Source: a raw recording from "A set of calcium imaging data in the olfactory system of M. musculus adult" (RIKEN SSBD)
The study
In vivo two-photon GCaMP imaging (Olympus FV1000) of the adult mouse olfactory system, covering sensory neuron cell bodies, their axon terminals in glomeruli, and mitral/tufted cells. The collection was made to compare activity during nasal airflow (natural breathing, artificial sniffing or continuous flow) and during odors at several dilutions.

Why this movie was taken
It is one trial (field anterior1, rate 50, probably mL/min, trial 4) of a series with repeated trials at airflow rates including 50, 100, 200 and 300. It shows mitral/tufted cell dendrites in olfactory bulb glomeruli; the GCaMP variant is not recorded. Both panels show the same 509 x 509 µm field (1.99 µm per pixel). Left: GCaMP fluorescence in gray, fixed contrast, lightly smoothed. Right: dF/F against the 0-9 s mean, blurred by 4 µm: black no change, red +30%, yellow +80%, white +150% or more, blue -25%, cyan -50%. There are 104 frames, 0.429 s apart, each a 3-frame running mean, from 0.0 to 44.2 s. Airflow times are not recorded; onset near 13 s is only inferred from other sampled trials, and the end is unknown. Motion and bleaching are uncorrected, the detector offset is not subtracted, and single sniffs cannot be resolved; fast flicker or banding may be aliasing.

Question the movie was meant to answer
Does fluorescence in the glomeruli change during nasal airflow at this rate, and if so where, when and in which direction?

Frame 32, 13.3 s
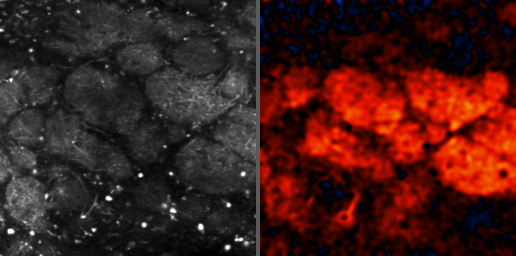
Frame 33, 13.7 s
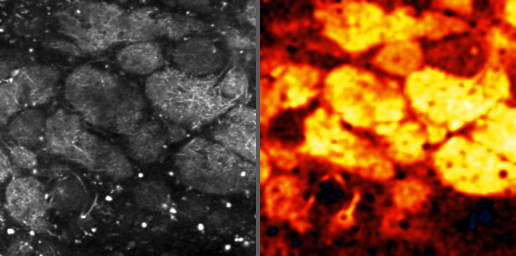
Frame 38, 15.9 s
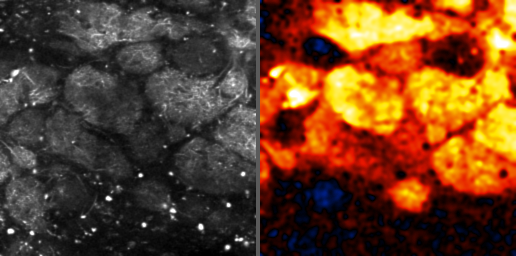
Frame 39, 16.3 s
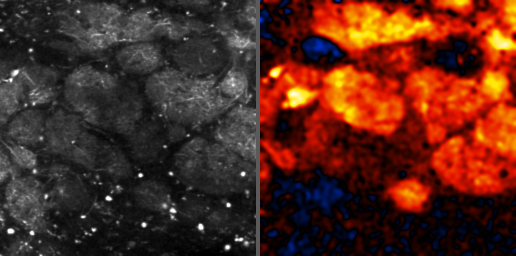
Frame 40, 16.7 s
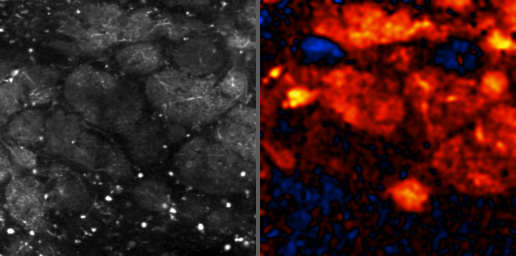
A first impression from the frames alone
Near-synchronous excitation at low flow ends within seconds, well before it ends at stronger flow. Seen: tufts in most glomeruli rise together from 13.3 s, peak at about 14.2-14.6 s and are near baseline by 17.6-18.0 s. Per the notes, other trials at this rate share this course, while single trials at 200 and 300 stay excited to about 23-24 s. Inference: if airflow lasts equally long at each rate, flow strength sets how long the bulb stays excited as well as how strongly. Near-threshold mechanosensory drive could adapt quickly, or feedback inhibition could win once input is weak. A short pressure transient or puff of residual odor at valve opening would give the same onset burst.

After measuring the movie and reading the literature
Similar burst at airflow onset; lasting activity scales
In one field of a mouse's olfactory bulb, 17 of 20 sampled glomerular regions fired a burst at the likely start of nasal airflow that was similar in size at four flow settings, whereas the lasting activity after it was nearly absent in 14 of those 17 at the lowest setting and mostly grew with flow.

The cause cannot be tested here: there is no flow or pressure trace, no filtered-air control and no receptor-axon recording, and only one trial each was opened at rates 100, 200 and 300. What follows is about one field in, presumably, one mouse.

The first reader saw that mitral/tufted dendrites are excited together at the lowest airflow rate and return near baseline within about four seconds. That is correct. The field is flat to 12.9 s, peaks at 14.6 s at +142%, and is at +5% by 18.0 s, without in-plane drift or clipping that could explain it. Two other rate-50 trials repeat it.

The higher rates change the description. Of 20 hand-placed regions, 17 respond. Their burst peaks are within 20% of the rate-50 value in 17 of 17 at 100, 11 of 17 at 200 and 10 of 17 at 300, with extremes of 0.57 and 1.71. The burst is therefore similar rather than strictly constant. After it comes a plateau, below 0.1 at rate 50 in 14 of 17 regions, above 0.1 in 10, 14 and 16 at the higher rates, and graded with rate in 13 of 17. In the field mean it ends at about 24 s at 100, 200 and 300. Weak flow thus lacks the plateau; it does not shorten one long response.

Did air stop early at 50? Region L steps up at 23.2-24.0 s in 3 of 3 rate-50 trials, above its quiet-period steps and in time with flow end at higher rates. But L was chosen after the fact, a second region passes in only 2 of 3, and the change map at 50 does not match that at 300 then. Early stopping is unlikely, not excluded.

Two causes stay close. Fast adaptation or inhibition after a strong onset response (about 40%) is favoured by the match between the rate-50 burst map and the plateau map at 300 (r 0.92). A similar surge when the valve opens (about 35%) would give the same pattern. Equal decay at 50 and 100 argues against washout of trapped odor. Saturation may help equalise bursts, since two weak regions do grow at 300.

Processing does not create the split: the separately rendered right panel agrees, and undoing the running mean leaves it.

The likely source is not open; its Figure 1E probably plots response against rate. The nearest opened paper, in rats, reports that deodorized airflow affects a minority of mitral/tufted cells and that low flow lowers firing (PMC3027679). The burst/plateau split is what may be new.

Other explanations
(1) Delivery surge: valve or pump opening gives a similar brief surge at each setting, then flow settles. For: similar peaks, graded plateau. Against, weakly: onset about 0.1-0.15 s later at 50, assuming common triggers. About 35%; cannot be tested without a flow log.
(2) Air stopped early in rate-50 trials. Against: region L steps up by 0.17-0.19 in 3 of 3 rate-50 trials at 23.2-24.0 s, above each trial's largest step in quiet periods (0.09-0.11), matching 23.6-24.0 s at higher rates. For, or at least not against: L was picked after seeing the data and starts to rise from about 21-22 s; botR exceeds its null in only 2 of 3 (0.13 v 0.12, 0.17 v 0.10, 0.03 v 0.10); farR falls at variable times; the change map at 50 does not match that at 300 near flow end (r 0.10 to -0.16 at 24.0-25.3 s). The shared change among rate-50 trials (0.39-0.45 at 23.6-25.7 s) drops to 0.22-0.29 without the selected regions, similar to a bump near 29 s. About 15%.
(3) Residual or carried odor. Against dead-volume washout: equal half-decay at 50 and 100. At 200 and 300 half-decay is later (medians +0.34, +1.06 s), but the plateau confounds it. Trace odor carried throughout the flow is not excluded. About 10%.
(4) Motion, bleaching or display clipping as main cause: excluded, though axial motion was not tested.

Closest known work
Nearest opened: PMC3027679 (rat, deodorized nasal airflow with simulated sniffing, passages read). Same: airflow without odor affects mitral/tufted cells (12 of 45), and firing is lower at low than basal flow (24 v 41 Hz). Differs: unit recordings at 200-800 ml/min; the passages read do not separate an onset burst from a plateau. Left as new, subject to the unread source: a similar burst with a rate-graded plateau across glomeruli in one mouse field.
PMC3398873 (opened, passages; rat dye imaging with odor): flow rate affects tonic response amplitude, little at 2 Hz sniffing.
PMC7378796 (opened, passages): sniff-locked calcium; cites Iwata 2017.
PMC13116878 (opened, passages): cites airflow responses of receptor axons in about half of glomeruli.
PMC8007577 (abstract only): airflow rate and respiration-locked bulb activity.

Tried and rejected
Rejected as main cause: in-plane motion, bleaching, display clipping.
Withdrawn: strict rate-independence of the burst (6 of 17 regions differ by more than 20% at 200, 7 of 17 at 300) and exclusion of indicator saturation.
Processing: the 3-frame mean blurs onset and decay by about 0.4 s but cannot make a 4-s burst or a 10-s plateau; undone, the burst still has three frames above +200% in each rate-50 trial. Gamma was inverted, and the right panel, made separately, agrees: 18.9-22.7 s brightness is 37-39 at 50, then 77, 148 and 221, with peaks 386-456. Detector offset is not subtracted and gray reaches 0, so absolute dF/F and thresholds are not calibrated.
Searches cover titles and abstracts only.

